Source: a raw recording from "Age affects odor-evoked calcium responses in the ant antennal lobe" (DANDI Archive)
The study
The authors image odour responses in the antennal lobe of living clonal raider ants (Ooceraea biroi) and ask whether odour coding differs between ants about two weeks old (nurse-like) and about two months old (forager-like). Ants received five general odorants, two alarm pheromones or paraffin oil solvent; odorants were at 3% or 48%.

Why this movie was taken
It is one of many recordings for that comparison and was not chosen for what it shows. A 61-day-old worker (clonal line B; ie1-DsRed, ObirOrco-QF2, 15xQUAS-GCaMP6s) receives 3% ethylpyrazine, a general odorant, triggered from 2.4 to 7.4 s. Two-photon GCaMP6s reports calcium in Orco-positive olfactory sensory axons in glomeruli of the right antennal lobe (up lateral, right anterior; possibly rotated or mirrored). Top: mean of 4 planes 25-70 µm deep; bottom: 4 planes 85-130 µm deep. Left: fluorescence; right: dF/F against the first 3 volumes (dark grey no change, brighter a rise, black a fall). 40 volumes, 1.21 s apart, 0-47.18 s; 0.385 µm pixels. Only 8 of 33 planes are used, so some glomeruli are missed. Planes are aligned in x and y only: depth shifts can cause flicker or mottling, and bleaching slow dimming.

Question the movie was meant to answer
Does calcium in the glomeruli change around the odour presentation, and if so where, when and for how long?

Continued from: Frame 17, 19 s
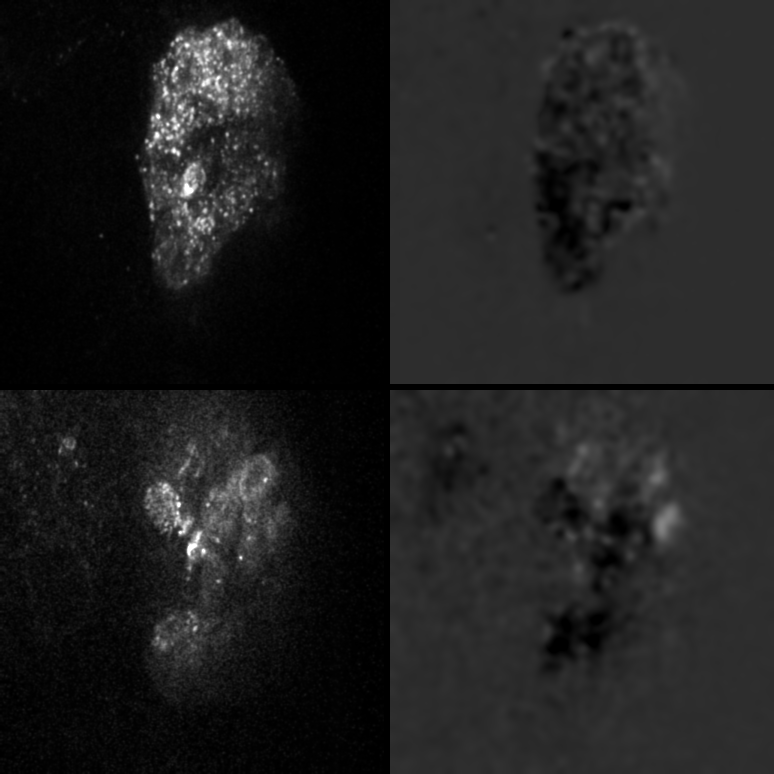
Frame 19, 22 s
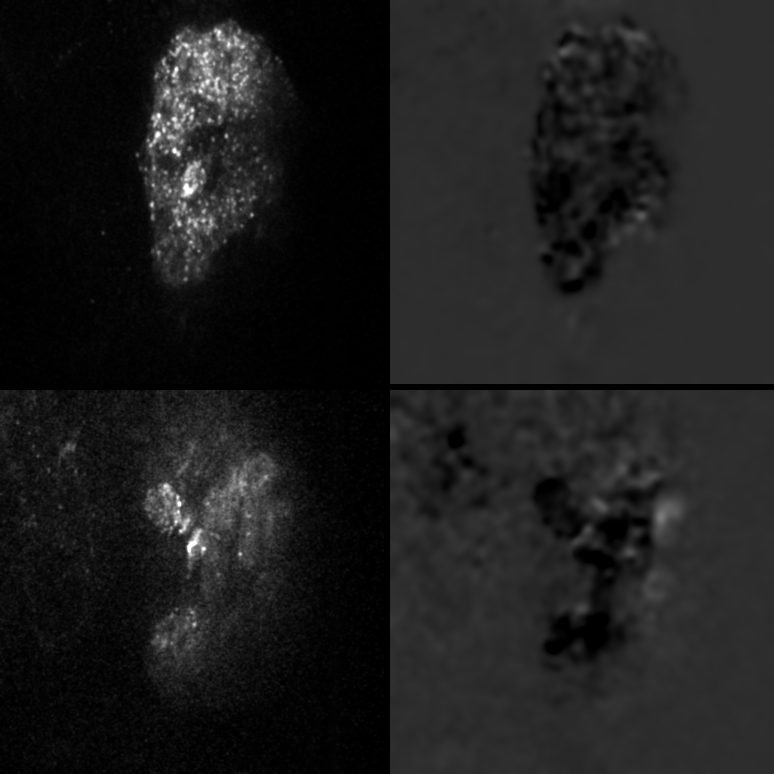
The lobe probably shifted in depth again about 14 s after the odour ended, and the small anterior spot dimmed with it. The spot was still compact and about 85% above baseline at 21 s, then fell to about 60% and looked more diffuse within one volume, just as the neighbouring ring-shaped glomerulus blurred and lost most of its rise. Its brightness therefore depends partly on which depth is in view. Most of the rise remains, however, well above the changes in its surroundings, so calcium in one receptor's axons probably stays raised after the odour.

The posterior glomerulus again fell as a rounded unit, deepest laterally, while the axon bundle beside it faded. That pairing repeats the one at 18 s and favours displacement over presynaptic inhibition. Superficially, the broad posteromedial fall broke into separate dark patches and the lateral neuropil became more mottled, consistent with tissue movement. The medial glomerulus stayed low, and no further glomerulus switched on as a unit.

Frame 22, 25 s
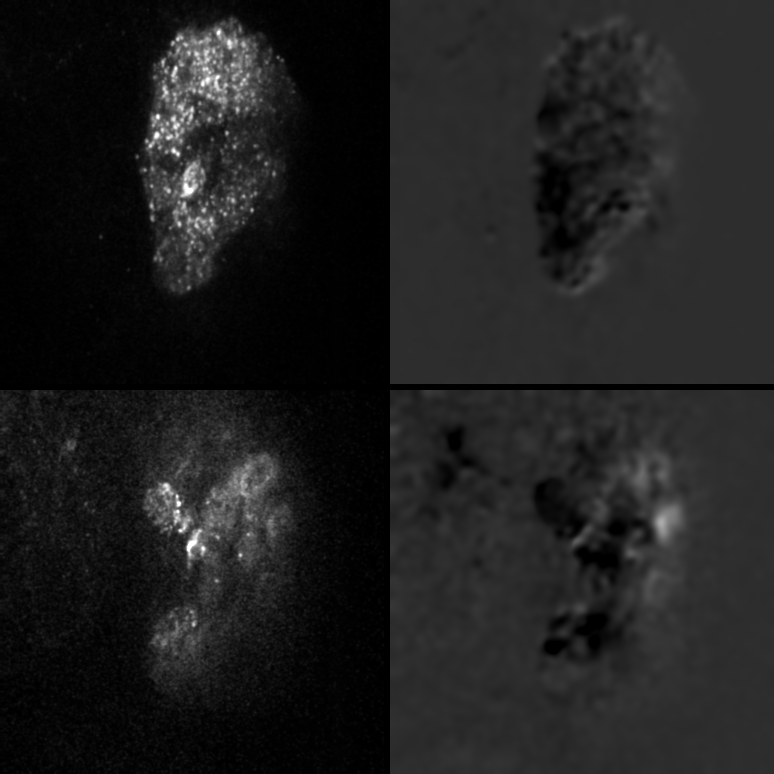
The sensory axons in the small anterior spot are at their brightest so far, more than twice baseline about 18 s after the odour ended, so the weakening at 22 s was temporary. The spot had tightened by 24 s, while the medial glomerulus fell almost solidly, and it stayed when that fall broke into patches one volume later. One receptor's axons have therefore probably held raised calcium since shortly after the odour. A faint rounded profile has become clearer at the spot, and the ring-shaped glomerulus just lateral to it has sharpened and risen along its anterior side, so a favourable depth probably supplies much of this latest step, though not the rise as a whole.

The posterior glomerulus became shallower at 23 s, then fell again, without a steady trend that would suggest inhibition. Superficially, a thin rise outlines the medial tip and anterior margin around a broad posteromedial fall, again suggesting movement rather than activation.

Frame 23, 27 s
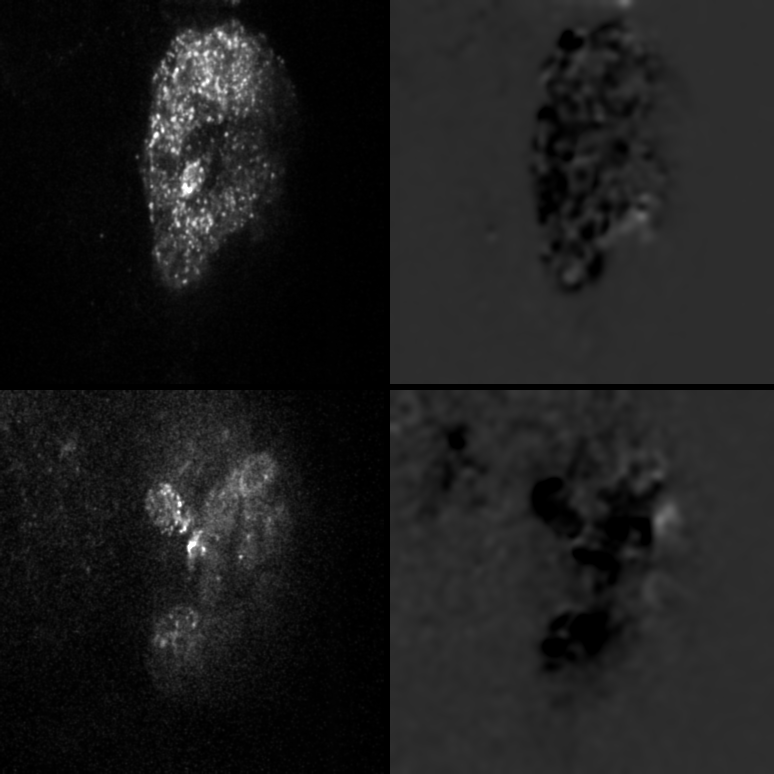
The lobe probably made a larger movement within this one volume, about 19 s after the odour ended, and no further population of sensory axons switched on. In the deep lobe, the posterior glomerulus, the anterior neuropil and the medial glomerulus all fell together. Losses this fast, crossing several glomeruli, fit displacement better than simultaneous inhibition of different receptors' axons. In the superficial neuropil, the broad posteromedial fall broke into small dark patches across the lobe, the terminals look less crisp, and the rise shrank to part of the anteromedial margin. A strip of signal also entered at the lateral edge of the field, consistent with tissue moving.

The small anterior spot lost about half of its rise and narrowed, while the ring-shaped glomerulus beside it blurred. The tissue around the spot dimmed nearly in proportion, so its contrast barely changed: depth explains the step from 25 s, but the spot is still about 60% above baseline. Its axons probably keep the calcium rise that followed ethylpyrazine.

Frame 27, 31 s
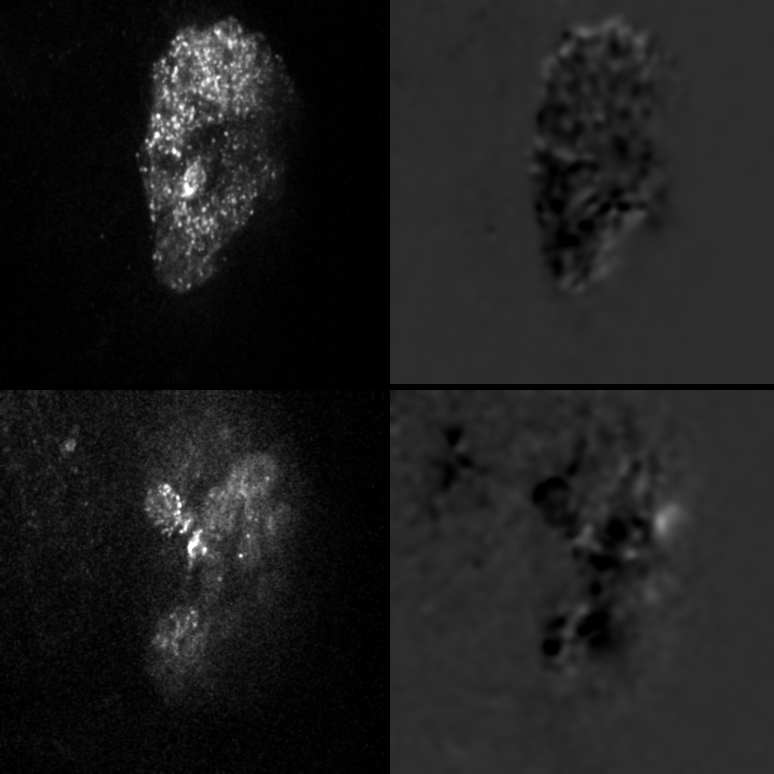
The lobe has largely recovered from its larger displacement, about 24 s after the odour ended, but not all at once. The posterior glomerulus became shallower from 29 s and was nearly back to patchy by 30 s, before dipping slightly again. The medial glomerulus and anterior neuropil stayed low until this volume, when the fall broke up and the bright terminals anteromedial to the posterior glomerulus rose. Such uneven recovery probably reflects the tissue tilting back. Superficially, a thin rise now outlines the lateral margin while falls deepen medially, which also fits tilt.

The small anterior spot recovered from about 60% to 90% above baseline, mostly in this volume, as the surrounding tissue came back. Its contrast with that tissue hardly changed from 28 to 31 s, so the axons' calcium was probably steady and only the view of them varied. A rise this lasting fits sustained sensory input after ethylpyrazine, from lingering odour or continued firing, better than repeated chance displacements of the same spot.

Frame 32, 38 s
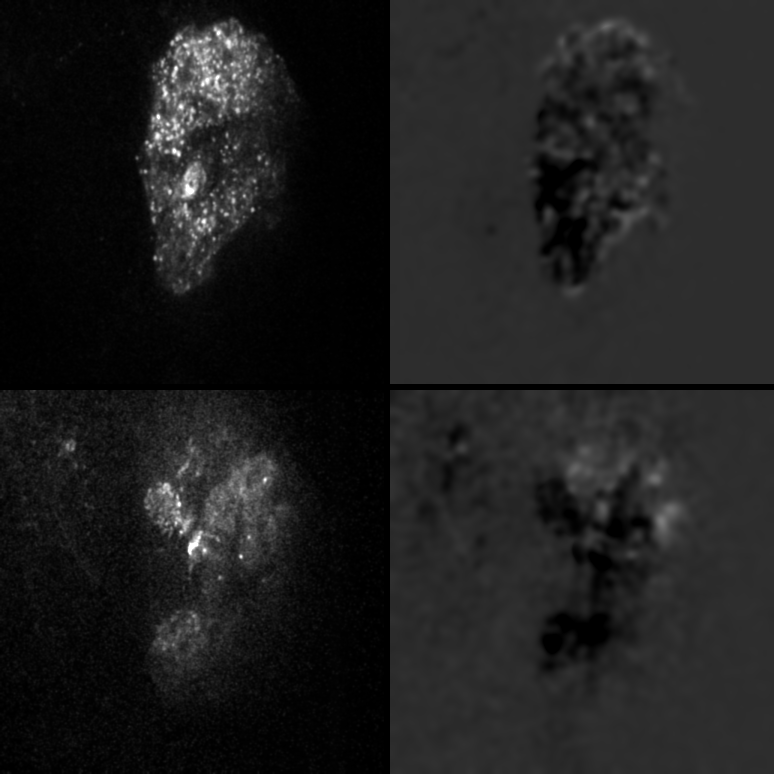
The deep lateral neuropil now shows a broad, diffuse rise just anterolateral to the posterior glomerulus, about 30 s after the odour ended. It was faint at 36 s and clearer one volume later. A branching process, probably an axon bundle, came into view there at the same time, so tissue from another depth probably supplies much of the increase. Late calcium entry into several axon populations is possible, but the rise follows no single glomerular outline.

The other glomeruli also suggest a tilt. The posterior one went from a rounded fall at 34 s to a shallower, patchy one, whereas the medial one partly recovered at 35-36 s and then fell almost solidly again. Superficially, the posteromedial fall deepened from 36 s while a thin rise lined the anteromedial margin.

The small anterior spot has kept its rise, still about 75% above baseline though a little less compact. Its axons have probably held calcium since shortly after the odour. A second small rise appeared at the ring-shaped glomerulus's anterior edge at 35 s, matching a bright point in its terminals; that one is not timed to ethylpyrazine.

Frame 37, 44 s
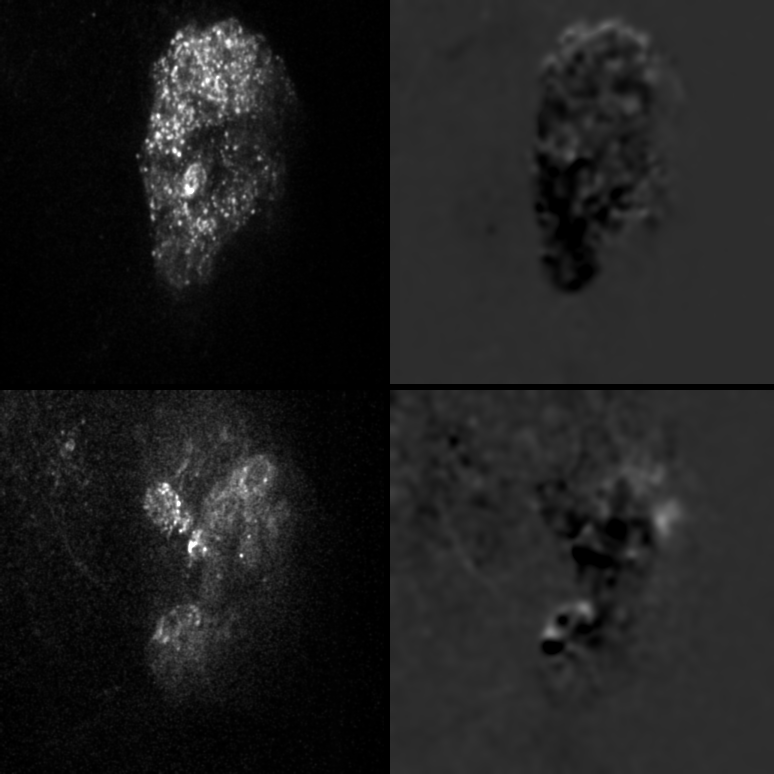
The medial deep glomerulus regained signal abruptly about 36 s after the odour ended, but its axons probably did not fire together. It was still largely below baseline at 42 s; one volume later its lateral and posterior edges rose above baseline around sharply dark spots, and its rim of terminals became distinct. That bright-edged patchwork suggests a different depth of the glomerulus in view. It also resembles the partial rise at 6 s, so its return without odour further weakens that rise as an ethylpyrazine response.

The broad rise beside the posterior glomerulus faded by 39 s, as a passing displacement would. The posterior glomerulus dipped as a rounded unit then, and has since become shallow and patchy. Superficially, the medial tip darkened as the lateral margin rose, again fitting tilt.

The small anterior spot held between about 65% and 85% above baseline throughout, slightly less distinct from its surroundings than at 25 s. Its axons probably still carry calcium raised shortly after the odour, declining only slowly if at all.

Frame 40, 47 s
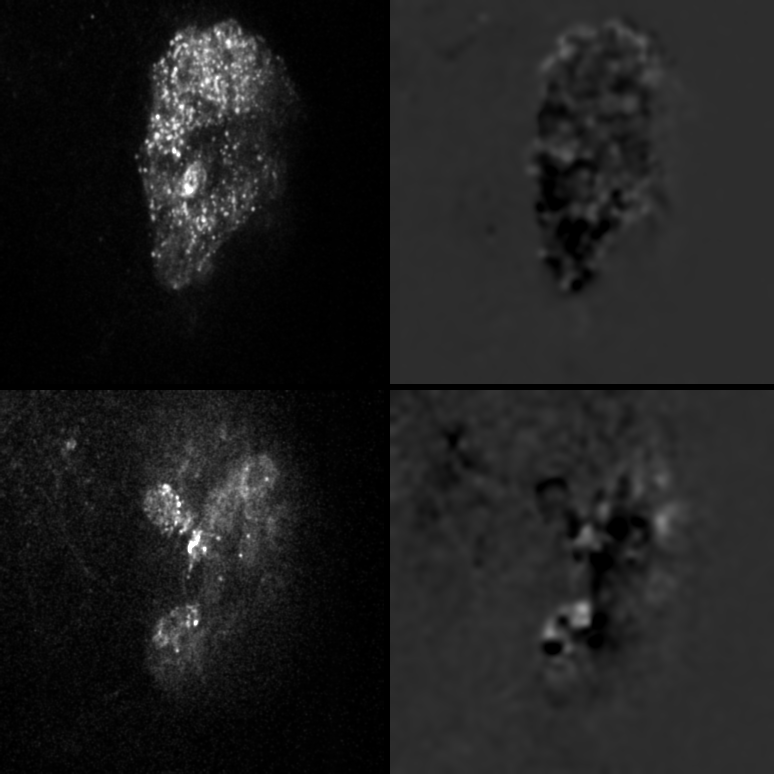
The recording ends, 40 s after the odour stopped, with one small anterior population of sensory axons still raised and the lobe still shifting between depths around it. The anterior spot is about 65% above baseline, less than at its peak but not recovered. It narrowed slightly as the neighbouring ring-shaped glomerulus blurred, so depth contributes. Because its onset about 6 s after the trigger was matched in a repeat in this ant and absent with isopropanol, it is probably a lasting response to ethylpyrazine.

The medial glomerulus shows the movement best. Its bright-edged patchwork disappeared at 45 s, left a posterior streak of fall at 46 s, then returned with nearly the same dark spots as at 44 s. Recovering one spatial pattern so exactly probably means the same depth came back into view, although the terminals at its anterolateral edge are now brighter. The superficial medial fall likewise eased at 45 s and returned. The posterior glomerulus keeps only a shallow fall, mainly along its lateral rim.

Responses in unsampled glomeruli, or ones smaller than the movement-related changes, would have been missed.

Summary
Orco-positive sensory neurons carry odour information from the antenna to the antennal lobe, where axons sharing a receptor typically converge on one glomerulus. GCaMP6s reports calcium in these axons, and so sensory input rather than lobe output. Before the odour (0-2 s), the axons showed only fine mottling, much of it from movement. During the trigger (2.4-7.4 s), no glomerulus brightened as a unit; the medial deep glomerulus rose partially at 5-6 s, then fell by 8 s. One small anterior spot, roughly 10 µm across, rose faintly at 8 s and clearly by 10 s. It then stayed about 50-120% above baseline to the end, brightest at 25 s and still about 65% up at 47 s. The lobe kept shifting or tilting throughout: signal fell across several deep glomeruli at 8, 13 and 27 s and returned unevenly, too fast and too widely for one receptor's axons falling silent. The medial glomerulus formed a bright-edged patchwork at 44 s that vanished and returned by 47 s, probably as one depth re-entered view.

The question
The movie answers this, with help from other recordings. Calcium probably rose in one small anterior glomerulus (or two adjoining ones) of the deep planes, starting about 6 s after the 3% ethylpyrazine trigger and lasting at least 37 s, without recovering by 47 s. Movement changed the spot's brightness from volume to volume (see 22 and 27 s), but its surroundings dimmed with it and its contrast stayed high. In another recording of this ant given ethylpyrazine, the corresponding place rose at the same time; with isopropanol it did not. Two other ants given ethylpyrazine also showed one compact, lasting rise starting at about 8-11 s, though I cannot say it was the same glomerulus. The delay is therefore probably at least partly odour travel. The partial medial rise at 5-6 s collapsed by 8 s and returned at 44 s without odour, so it was probably movement. Weak responses could hide beneath movement, and most planes are missing.

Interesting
1. The anterior rise outlasted a 5 s pulse by 40 s. GCaMP6s decay alone is too fast to explain this. Odour lingering at the antenna, continued firing or calcium release from stores could; in fly sensory axons, 5 s odours recruit store calcium and longer odours give sustained responses (PMC3226658). I am fairly confident of a response, less so of its true duration, because slow drift in depth could add to it. Measuring odour at the antenna and imaging all 33 planes aligned in depth, with solvent trials, would separate these.

2. The lobe moved before the odour as well as after it: its largest superficial rearrangement came between 0 and 1 s. Muscle contraction or haemolymph pumping could move the brain. I am confident of movement, and nothing here ties its start to odour. Filming the body alongside imaging would show its cause.

3. The posterior deep glomerulus stayed below baseline from 5 s, repeatedly dipping as a rounded unit (7-11, 18, 21-22 and 39 s). Presynaptic inhibition is possible, but axon bundles changing beside it favour displacement, and the corresponding region also dimmed, less deeply, with isopropanol; bleaching may add. My confidence in inhibition is low. A calcium-insensitive reference, then blocking GABA receptors, would separate these.

